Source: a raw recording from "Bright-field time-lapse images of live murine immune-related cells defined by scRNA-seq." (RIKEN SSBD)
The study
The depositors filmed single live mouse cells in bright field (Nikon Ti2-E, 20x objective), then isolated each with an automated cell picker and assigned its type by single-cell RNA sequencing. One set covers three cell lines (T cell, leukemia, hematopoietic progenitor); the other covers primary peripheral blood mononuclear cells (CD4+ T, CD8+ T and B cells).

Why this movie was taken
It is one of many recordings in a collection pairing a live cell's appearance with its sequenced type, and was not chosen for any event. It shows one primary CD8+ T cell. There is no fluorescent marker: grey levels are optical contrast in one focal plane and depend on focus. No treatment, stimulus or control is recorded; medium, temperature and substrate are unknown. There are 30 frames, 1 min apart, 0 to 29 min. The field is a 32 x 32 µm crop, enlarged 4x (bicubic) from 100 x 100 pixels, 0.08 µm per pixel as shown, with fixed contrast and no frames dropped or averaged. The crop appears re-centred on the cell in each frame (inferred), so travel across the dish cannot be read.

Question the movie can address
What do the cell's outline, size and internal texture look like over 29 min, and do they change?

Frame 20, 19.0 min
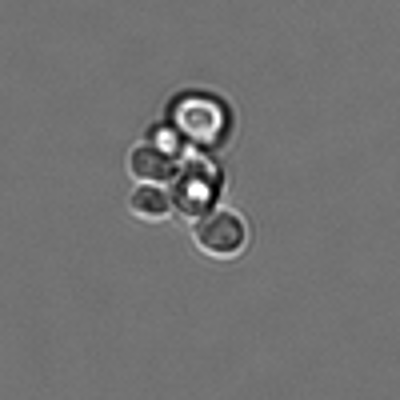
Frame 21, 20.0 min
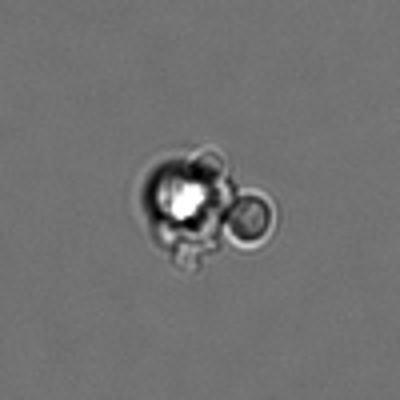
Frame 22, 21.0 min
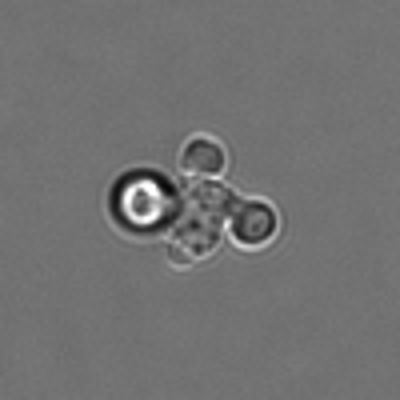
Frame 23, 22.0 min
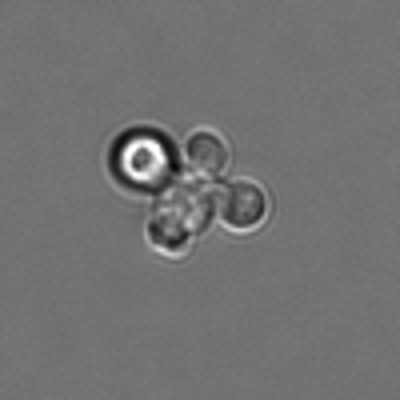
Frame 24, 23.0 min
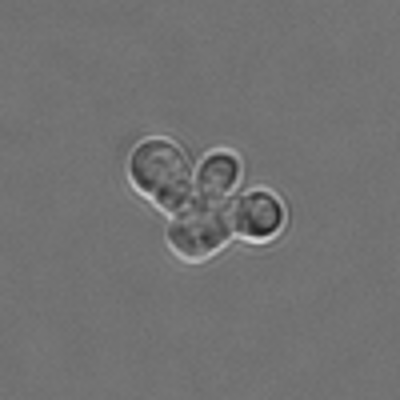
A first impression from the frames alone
Lobes become fewer and the chain shortens almost steadily, like a drop relaxing. The frames show at least six parts at 19 min, four at 21 to 23 min, three at 24 min, a body with one end bleb at 25 min and a single body from 26 to 27 min. Longest span falls through about 14, 12.5, 10.5, 9 and 8 µm from 23 to 27 min, roughly 1 to 2 µm per minute, and then levels off. The earlier blebs instead changed from minute to minute with no trend. This suggests two regimes: active, uncoordinated blebbing, then coarsening. Cortical tension emptying small lobes into larger ones would do this, as would a re-formed contractile cortex. A passive, tension-driven relaxation needs no coordinated bleb-by-bleb retraction and could occur even in a cell running down.

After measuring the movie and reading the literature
A badly blebbed T cell rounds up again
In one film, a mouse killer T cell that had broken out into large bubbles became a smaller, round cell again over about five minutes; the film cannot tell whether it pulled the bubbles in actively or relaxed like a liquid drop.

The mechanism cannot be tested here: there is no inhibitor, no death marker, one focal plane and one frame a minute. What can be checked is whether one CD8+ T cell, after breaking into large blebs at 12-13 min, rounds up steadily like a drop.

It does round up, in 1 of 6 movies. The longest span falls from 14.7 µm at 21 min to 8.6 µm at 29 min, and three thresholds agree. Only four steps, from 23 to 27 min, clearly exceed scatter. The fall does not start at 19 min: until 21 min the span alternates between about 12 and 15 µm, and a lower bulge may still be growing at 22 min. One-way shortening lasts about five minutes.

The drop analogy is weaker. An exponential is never the best of three fits, but the curve shape depends on the window: logistic from 21 min, line plus plateau from 23 min. The right-hand lobe stays at 3.4-3.8 µm from 21 to 25 min while the cell shortens, and the same fit finds shrinkage in synthetic lobes. It was larger, 4.2 µm, at 18 min, if it is the same lobe. The top lobe, in contrast, shrinks from 3.6 to 2.8 µm and disappears. Growth of the largest lobe was not found, though its fits failed at the last two times. So 'small lobes empty into larger ones' is not shown, nor fully excluded.

Projection could account for some of the shortening. Lobes move through focus at 22-23 min, and the right lobe's circle is still visible inside the outline at 25 min, as it would be if it lay over the body. A rim bridging lobe and body, and a single round outline for three frames, argue against folding alone.

Speed does not choose a mechanism. Human T cells round up 1-5 min after leaving a pipette, as drops under cortical tension. Single blebs retract in 1-2 min in one account, and in 22 s or 64 s on average in stem cells. A crawling CD8+ cell here shortens 5.8 µm in 4 min. Cortical tension is largely motor-driven (established knowledge), so drop-like does not mean running down.

One CD4+ cell (plate6_63) becomes lobed late, and its film ends there. The full cycle is seen once.

The record says nothing on this and no paper was found. Bleb retraction and drop-like rounding of T cells are both known; the nearest paper is PMC10225623. What is left is one unprompted example, with an end area about 0.78 of the start. Whether the cell was recovering or dying is unknown.

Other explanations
The probabilities overlap and are not exclusive. 
1. Active retraction of separate blebs, each with its own cortex, without replacement (about 35%). For: single-bleb retraction of 1-2 min (PMC4632591), or means of 22 s (dynamic) and 64 s (apoptotic, some over 6 min) in hESC (PMC6414319); lobes go one at a time; the top lobe shrinks before it goes. Against: the right lobe does not shrink while the span falls. 
2. End of the blebbing phase of apoptosis or other injury, as the cell's state (about 45%; fits either mechanism). For: violent blebbing, smaller end cell. Against: no detached bodies seen. No death marker; sequencing success does not rule out early apoptosis. 
3. Coarsening, small lobes emptying into large ones (about 15%). For: the top lobe shrinks and vanishes before the other two. Against: the right lobe is constant at 21-25 min and no growth of the largest lobe was measured, though its fits failed at 24-25 min. 
4. Tipping or folding in projection as a large part of the shortening (about 20%). For: lobes move through focus (bright to grey at 22-23 min), and the right lobe's circle is still visible inside the outline at 25 min, as overlap would give. Against: the rim bridges lobe and body, and the end outline is single, round and stable for 3 frames. One focal plane cannot settle it. 
5. Segmentation artefact (<3%): three thresholds agree.

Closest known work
Nearest: PMC10225623 (opened passages): human T and CD8+ T cells as viscous drops with cortical tension, round again 1-5 min after expulsion from a pipette. Same: cell type, time scale. Differs: human, imposed deformation, no blebs. Left as new: only an unprompted example, in one mouse CD8+ cell, of severe blebbing ending in a round cell. 
PMC6414319 (opened): dynamic and apoptotic blebs in hESC, retraction means of 22 s and 64 s, a rounding stage between phases. Differs: adherent stem cells, states told apart by markers. 
PMC4632591 (opened passages): bleb retraction in 1-2 min; its model needs membrane shrinkage along with cortex retraction. Differs: single bleb, theory. 
PMC10329692 (opened passages): neuronal cells recover from profound blebbing after ethanol is removed. Differs: slower, other cell type, known stressor. 
PMC12384366 (not opened, abstract): blebbing in apoptotic HeLa cells.

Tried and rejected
Segmentation artefact: rejected, three thresholds agree. Repeated frames: none. Steady decline from 19 min: rejected, span alternates until 21 min. Single exponential: never the best of three fits, not decisive on 7-9 points. My first reading that the curve clearly starts slowly: withdrawn, it depends on including 21-22 min. The a check fits started at 22 min, not 21 as I first wrote. Growth of the largest lobe: not found, but the test is incomplete. Lobe-fit reliability: tested on synthetic lobes, error at most 0.05 µm; real lobes overlapping the body could do worse. Rates as a test between drop relaxation and bleb retraction: rejected, published times overlap. Shortening as specific to this cell: rejected, a crawling cell shortens as fast. Last literature search refused (limit), so classic apoptosis time-lapse papers were not checked.

